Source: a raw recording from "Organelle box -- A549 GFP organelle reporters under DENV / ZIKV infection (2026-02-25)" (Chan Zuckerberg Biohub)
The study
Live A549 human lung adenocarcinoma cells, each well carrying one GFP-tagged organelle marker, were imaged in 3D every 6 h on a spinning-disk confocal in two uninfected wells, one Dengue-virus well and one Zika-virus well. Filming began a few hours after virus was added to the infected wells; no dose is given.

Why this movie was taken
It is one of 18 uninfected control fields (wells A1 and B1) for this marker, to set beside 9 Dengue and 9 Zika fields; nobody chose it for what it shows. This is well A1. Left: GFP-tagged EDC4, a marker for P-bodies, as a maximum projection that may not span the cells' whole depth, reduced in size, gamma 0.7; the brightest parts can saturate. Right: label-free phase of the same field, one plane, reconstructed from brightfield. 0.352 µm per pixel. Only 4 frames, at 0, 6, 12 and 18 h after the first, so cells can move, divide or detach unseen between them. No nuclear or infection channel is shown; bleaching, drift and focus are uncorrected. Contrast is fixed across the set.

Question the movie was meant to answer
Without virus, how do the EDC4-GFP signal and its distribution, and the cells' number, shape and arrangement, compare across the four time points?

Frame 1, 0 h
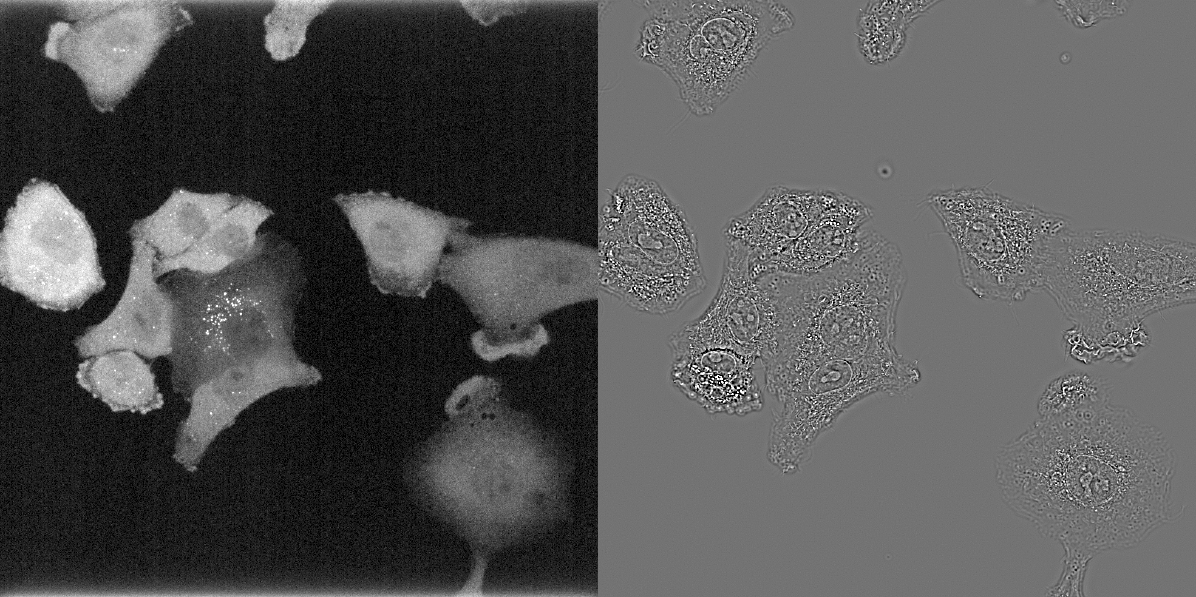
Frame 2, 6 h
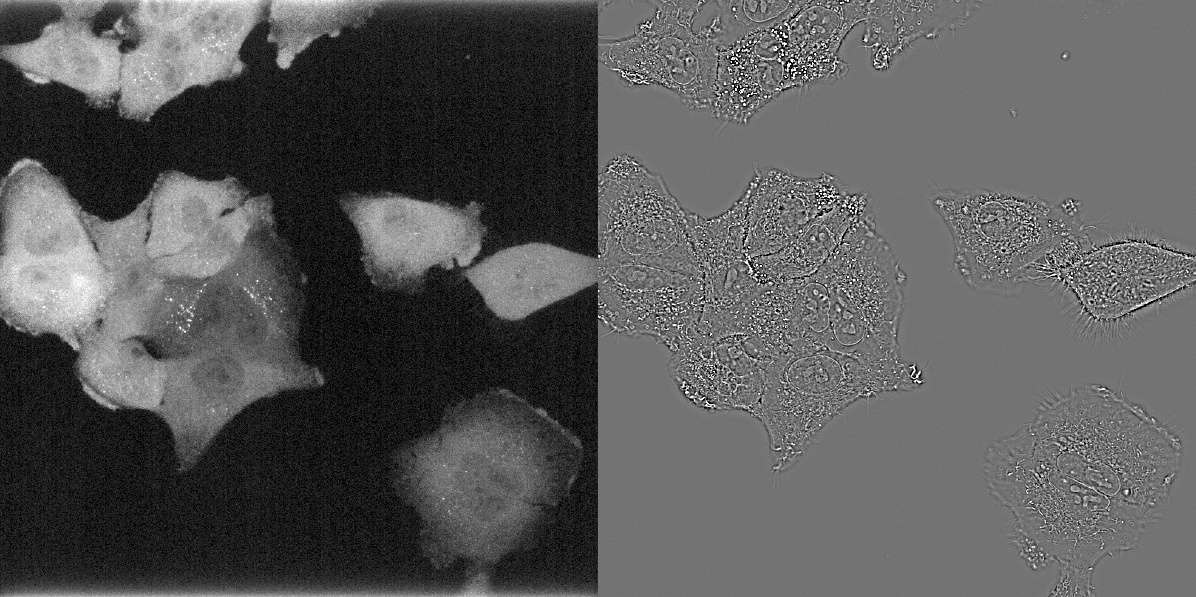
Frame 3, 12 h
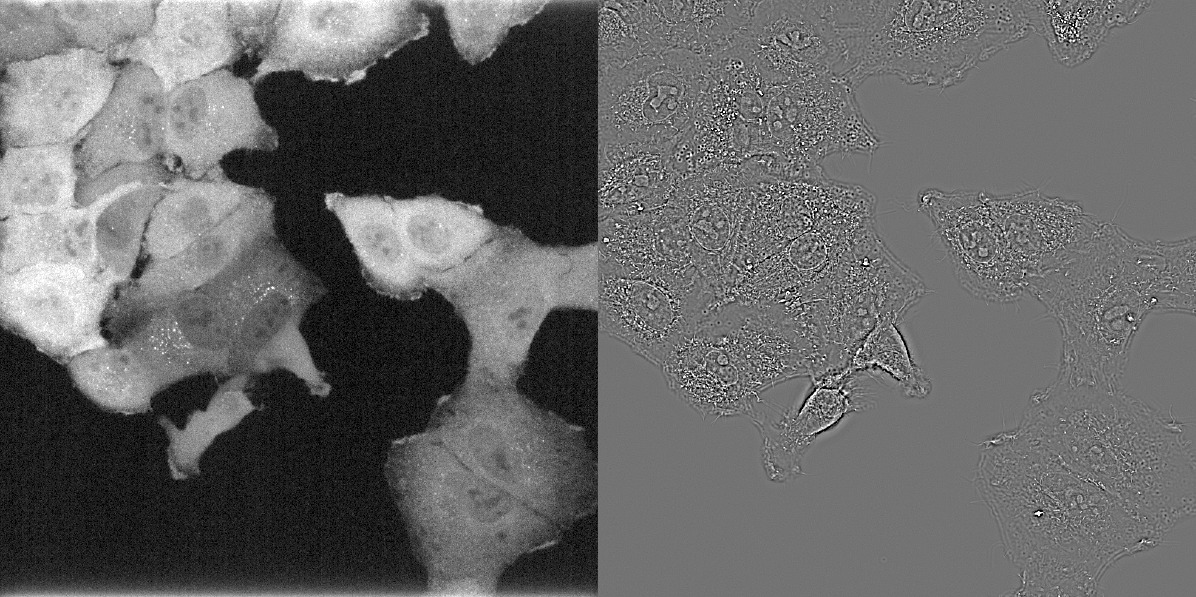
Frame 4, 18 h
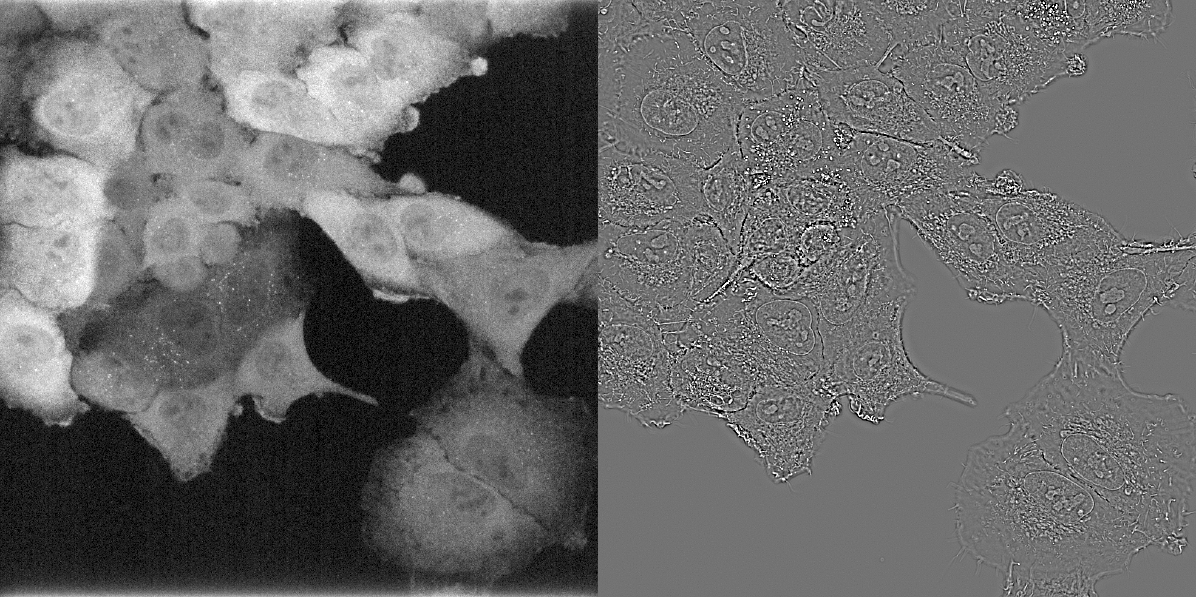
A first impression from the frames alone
Bright EDC4 puncta nearly vanish over 18 h while the diffuse pool is maintained. Measured puncta density falls from about 40 to 23, 11 and 2 per 10,000 µm² of cell area. Median diffuse signal rises modestly to 12 h, then eases, and three other uninfected fields also decline. Simple bleaching of all the GFP fits poorly. One untested reading is recovery from stress: plating, medium change or transfer to the microscope could have raised P-bodies just before filming, and they then relax. Growing cell contact, changing translation, loss of granule autofluorescence, or focus and projection depth are rivals. In a virus comparison this baseline decline could be mistaken for virus-driven P-body loss.

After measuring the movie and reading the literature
Bright specks fade over 18 hours without virus
In four of four uninfected fields of lung cancer cells, bright specks in the P-body channel become much scarcer over 18 hours; in the three patches followed they all dim, two of the three also lose specks, and whether the specks are P-bodies is untested.

What could not be tested comes first. There are no full-depth stacks, no late-exposed well, no P-body co-stain and no untagged cells, so why the specks fade, and whether they are P-bodies, stays inferred.

What is seen: bright-puncta density in this movie falls from 43 to 27, 17.5 and 5.6 per 10,000 µm² (net of inverted-image counts about 40, 19, 11, 2), while diffuse signal is kept (82, 95, 108, 91). All three other control fields opened are also lower at 18 h than at 0 h, in both wells, though not at every step, and one is at noise level after the first frame. Spots injected at fixed brightness are recovered similarly at all times, so brighter cytoplasm does not hide them.

'Nearly vanish' overstates it. Analysed cell area grows 2.5-fold, which supplies 28-44% of the log fall. In the dim territory the twenty brightest specks halve in brightness (71 to 36), and specks stay plain at 18 h. Their number is 50, 33, 39, 38 raw or 27, 27, 33, 38 net at a low threshold, but 36 falls to 15 at a higher one. All three tracked patches dim; two of three also lose specks. Dimming through a threshold is thus part of the effect; real loss is not excluded.

Identity is doubtful. In U2OS, P-bodies average 4-7 per cell and are not detected in mitosis (PMC3534667). Here tens cluster by one nucleus, their density does not rise steadily with diffuse EDC4-GFP, and one of two metaphase cells clearly keeps specks (10 versus 0 inverted; the other 9 versus 7). Yet that cell is in a dengue well, and phase shows no consistent granule beneath the specks. Long-lived granules losing fluorescence are my favoured but modest reading (about 50% for the dimming account); relaxation of handling-induced P-bodies has about 25%.

Could projection have produced this? In part. The maximum projection may miss cell depth, image reduction softens small spots, and edges are softest at 18 h in three of four controls. Against it as the sole cause, the fourth control sharpens while its puncta fall, and both virus fields soften at 18 h while their puncta rise.

One dengue and one Zika field fall to 12 h, then rise; with one field each this is only a lead. No source paper was found. The use of the finding is practical: compare virus fields with time-matched controls.

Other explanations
1. P-bodies raised by plating or handling, then relaxing: about 25%. For: all fields fall together to 12 h, diffuse signal is kept, and 2 of 3 patches lose specks. Against: 1 metaphase cell retaining specks; no rise with diffuse EDC4. Deciding test (late first exposure) not available.
2. Focus or projection depth: about 15%. For: GFP edges are softest at 18 h in main, other3 and other2 (main 0.057, 0.048, 0.057, 0.042); net spot shoulder slightly larger at 18 h. Against: in other4 edges sharpen (0.062 to 0.074) while puncta fall; in the Zika and dengue fields edges soften at 18 h while puncta rise; near-core spot width little changed (0.38, 0.37, 0.37, 0.41).
3. Cell contact, spreading or cell cycle as main cause: about 10%. For: coverage rises 0.35 to 0.67 with the fall. Against: one Zika field falls 64 to 14 at coverage 0.68-0.70, confounded by infection.
4. Equal bleaching of all GFP: not supported, as diffuse signal is kept in the main movie; it does fall in other3 (106 to 82) and other2 (102 to 75), so some bleaching with resynthesis is possible.
5. Noise, saturation or masking as sole cause: rejected for 0-12 h (inverted controls, injection); at 18 h the z>7 count is near noise.

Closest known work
Nearest, opened at matched passages: PMC3534667. Same: P-body numbers followed in uninfected cells over hours (live GFP-Dcp1a; fixed anti-Hedls/EDC4 in U2OS); they vary with the cell cycle, 4±2 in G1 and 7±3 in S/G2, not detectable in mitosis, no mother-daughter correlation. Differs: other cell line, no steady 18 h decline. Left as new: only the baseline drift in this reporter dataset, cause unknown.
PMC9987799 (opened at matched passages): EDC4 interactions; no time drift seen there.
PMC13615683 (opened at matched passages): DYRK1B regulates P-bodies; no time drift seen there.
PMC10978804 (not opened): DDX6 and P-body assembly; differs in question.
PMC10740933 (not opened): lipofuscin autofluorescence, retinal; not A549.

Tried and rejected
Low absolute threshold (D>10): mostly noise. Shift-registering puncta to phase granules: no consistent offset or sign, so it neither supports nor excludes granules. Masking by brighter cytoplasm: rejected by injection. 'Number fully conserved, only dimmer': my earlier reading, narrowed because it holds in at most 1 of 3 patches and depends on threshold. Confined to dim cells: rejected, the fall occurs across most diffuse bins. Literature searches on density or handling, lifetime/bleaching (32), and flavivirus and P-bodies (24, 29, 37) gave no matching time course; absence from these few searches is weak evidence.

